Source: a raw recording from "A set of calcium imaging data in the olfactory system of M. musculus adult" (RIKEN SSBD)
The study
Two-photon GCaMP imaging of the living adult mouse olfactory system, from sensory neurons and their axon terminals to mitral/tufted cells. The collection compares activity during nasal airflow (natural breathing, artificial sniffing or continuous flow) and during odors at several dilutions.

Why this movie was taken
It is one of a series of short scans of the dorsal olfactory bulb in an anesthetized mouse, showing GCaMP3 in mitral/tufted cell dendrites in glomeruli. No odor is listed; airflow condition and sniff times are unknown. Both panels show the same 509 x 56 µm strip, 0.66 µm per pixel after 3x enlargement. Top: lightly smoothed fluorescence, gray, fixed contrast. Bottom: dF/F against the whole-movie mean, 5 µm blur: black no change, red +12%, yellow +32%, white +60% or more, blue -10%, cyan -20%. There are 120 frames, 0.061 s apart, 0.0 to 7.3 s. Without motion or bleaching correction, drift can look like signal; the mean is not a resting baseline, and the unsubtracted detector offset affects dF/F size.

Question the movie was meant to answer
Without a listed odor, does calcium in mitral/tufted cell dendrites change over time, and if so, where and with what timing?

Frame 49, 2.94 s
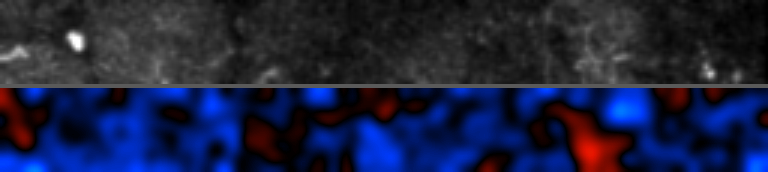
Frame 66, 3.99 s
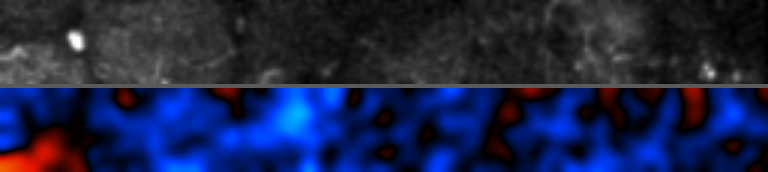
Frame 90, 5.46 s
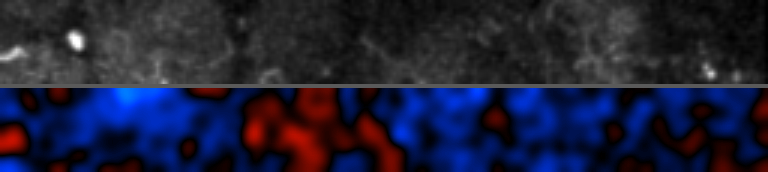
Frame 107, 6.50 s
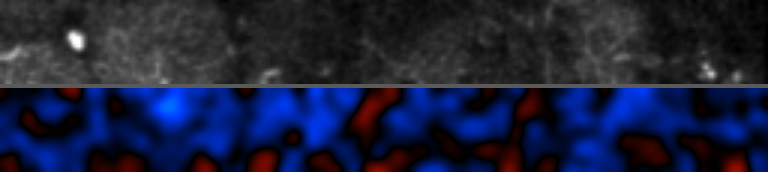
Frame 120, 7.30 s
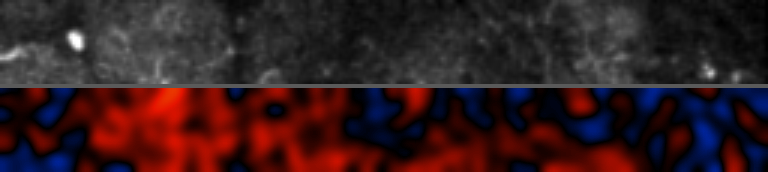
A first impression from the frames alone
The middle patch brightens as a whole and outlasts the large patch's cycle. Seen: at 6.01 s the patch is filled almost evenly up to an abrupt border, at about 11-12%, while the large patch is much weaker. My notes put it still near 9% at 6.07 s, when the large patch is at its mean. Known: tufts in one glomerulus share receptor-specific input. Inference: one glomerulus received stronger or prolonged drive, perhaps a spontaneous glomerular burst.

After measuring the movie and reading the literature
One glomerulus briefly departs from a shared rhythm
With no odor listed, one patch the size of a single smell-processing unit in an anesthetized mouse's brain brightened once as a sharply outlined block, more strongly and slightly later than a shared rhythm predicted; smaller, larger and opposite departures occur elsewhere in this scan and in one of two other fast scans.

Limits first. There is no breathing trace, red marker, z-stack or sensory-axon recording, so the cause cannot be tested, and this is one full event in one patch, in 1 of 20 cycles.

The observation holds. Between 5.89 and 6.07 s a block of neuropil about 75 µm wide fills nearly evenly to about 10% and falls off steeply at both sides. At 6.07 s it is still at 7.7% when the large left patch is below its mean. Position, structure and a bright nearby cell are steady. The scan is one plane, and neither baseline nor blur could create such a block; gray shows the rise too, with a more ragged left border. The outline also emerges when the event frames are excluded, so the patch behaves as a unit at other times. That it is one glomerulus is inferred.

Much of the strip shares a 2.85 Hz rhythm, probably breathing. The patch usually peaks 13 ms after the large patch; here it lags by 73 ms, the longest of 20 cycles, although another reached 65 ms. A first model left a residual of five standard deviations, but with held-out windows this falls to 3.9, or 3.1 with more predictors, against 2.9 at most elsewhere. 'Outlasts' is also slight: 0.20 s against 0.17 s. The rhythmic part has ordinary size; the height owes much to a slow rise that the large patch partly shares. A field-wide large breath is unlikely, as the other regions' mean cycle is small then.

Similar departures are counted in main (4 positive, in 3 patches) and movie 29 (11 positive, at 3 locations), above circular-shift means of 0.4 and 2.3; movie 17 gives none. Negative departures are about as frequent, 5 and 8, so these look like two-way fluctuations and not specifically bursts. Examples in movie 29 brighten while the rest of the field darkens.

The best explanation is ordinary local variation of ongoing mitral/tufted activity shared within a glomerulus, on a breathing rhythm. The single-unit part of the first reader's interpretation is supported; stronger receptor drive and a spontaneous burst are both untested. In rats, spontaneous bulb firing survives nerve block, so receptor drive should not be assumed.

The nearest paper opened, PMC8059884, already shows odor-free glomerular transients in mitral/tufted cells; PMC3578271 saw none in neuropil except with deep breaths. What remains is one measured cycle-level departure. The likely source paper could not be read.

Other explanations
(a) Ordinary breath-locked cycle with variable gain and lag, on a slow rise shared with the large patch: about 18%. For: patch follows the large one (r=0.75 at zero lag, 0.59 at +1 frame); out-of-sample z only 3.1-3.9; large patch slow level also high. Against: largest residual in both models and both panels; outline confined; the mean cycle of the other regions is small here (3.4; range 1.5-7.3), so it is not a field-wide large breath. (b) Focus shift: about 4%. For: no z-stack or red marker. Against: stable structure, shift and soma. (c) Hemodynamic change: about 2%; not tested directly; brightening about 10% in 0.2 s in a confined patch argues against. (d) Noise, blur or colour mapping: <1%; many pixels in four successive frames, and present in gray. Sensory input, tufted-cell burst, centrifugal drive and disinhibition are sub-cases of the favoured explanation and cannot be separated here.

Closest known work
Nearest opened: PMC8059884 (passages only). Its Fig. 6F caption describes spontaneous transients in one glomerulus without odor, in glutamate and mitral/tufted calcium sensors. Same: odor-free M/T glomerular transients. Differs: indicator; no neighbour-by-neighbour cycle comparison in passages read. Left as new: only the measured single-cycle departure of one patch from its neighbours, a description and not a mechanism. Also opened: PMC7378796 sniff-locked OSN and M/T calcium, averages, OSN locking 'somewhat variable'; PMC6597857 clean-air inhalation patterns and fluctuating baselines, mostly single cells; PMC13116878 basal glomerular activity with similar levels within a glomerulus, awake, suppressed by anesthesia in most glomeruli; PMC3578271 contrast: no spontaneous glomerular neuropil transients except with deep breaths; PMC3166066 rat bulb spontaneous firing persists after nerve block; PMC4254087 rat mitral bursts, far slower, asynchronous even between adjacent cells. Slice work on glomerulus-synchronous long-lasting depolarizations and external tufted bursts is from memory, not opened.

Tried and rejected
Movement, focus change, saturation, repeated frames: nothing found. Could processing have made it? The strip is one optical plane, not a projection. The whole-movie mean baseline shifts values but cannot make a four-frame event; the 5 um blur smooths edges but cannot create a 75 um block; gray shows the rise without the dF/F map, though with a ragged left edge. The excerpt is the whole 7.3 s, too short for a rate. In-sample z=5 was replaced by cross-validated 3.1-3.9. Frames 13-15 (columns 120-160) pass as a compact residual event, z 2.9 out of sample, but the raw outline is weak and right-shifted, so it is not counted as a second full event. 'Flare' or 'burst' as a general description was rejected because of the negative events. Same outline in other scans: not testable (field cross-correlations 0.11, 0.13).

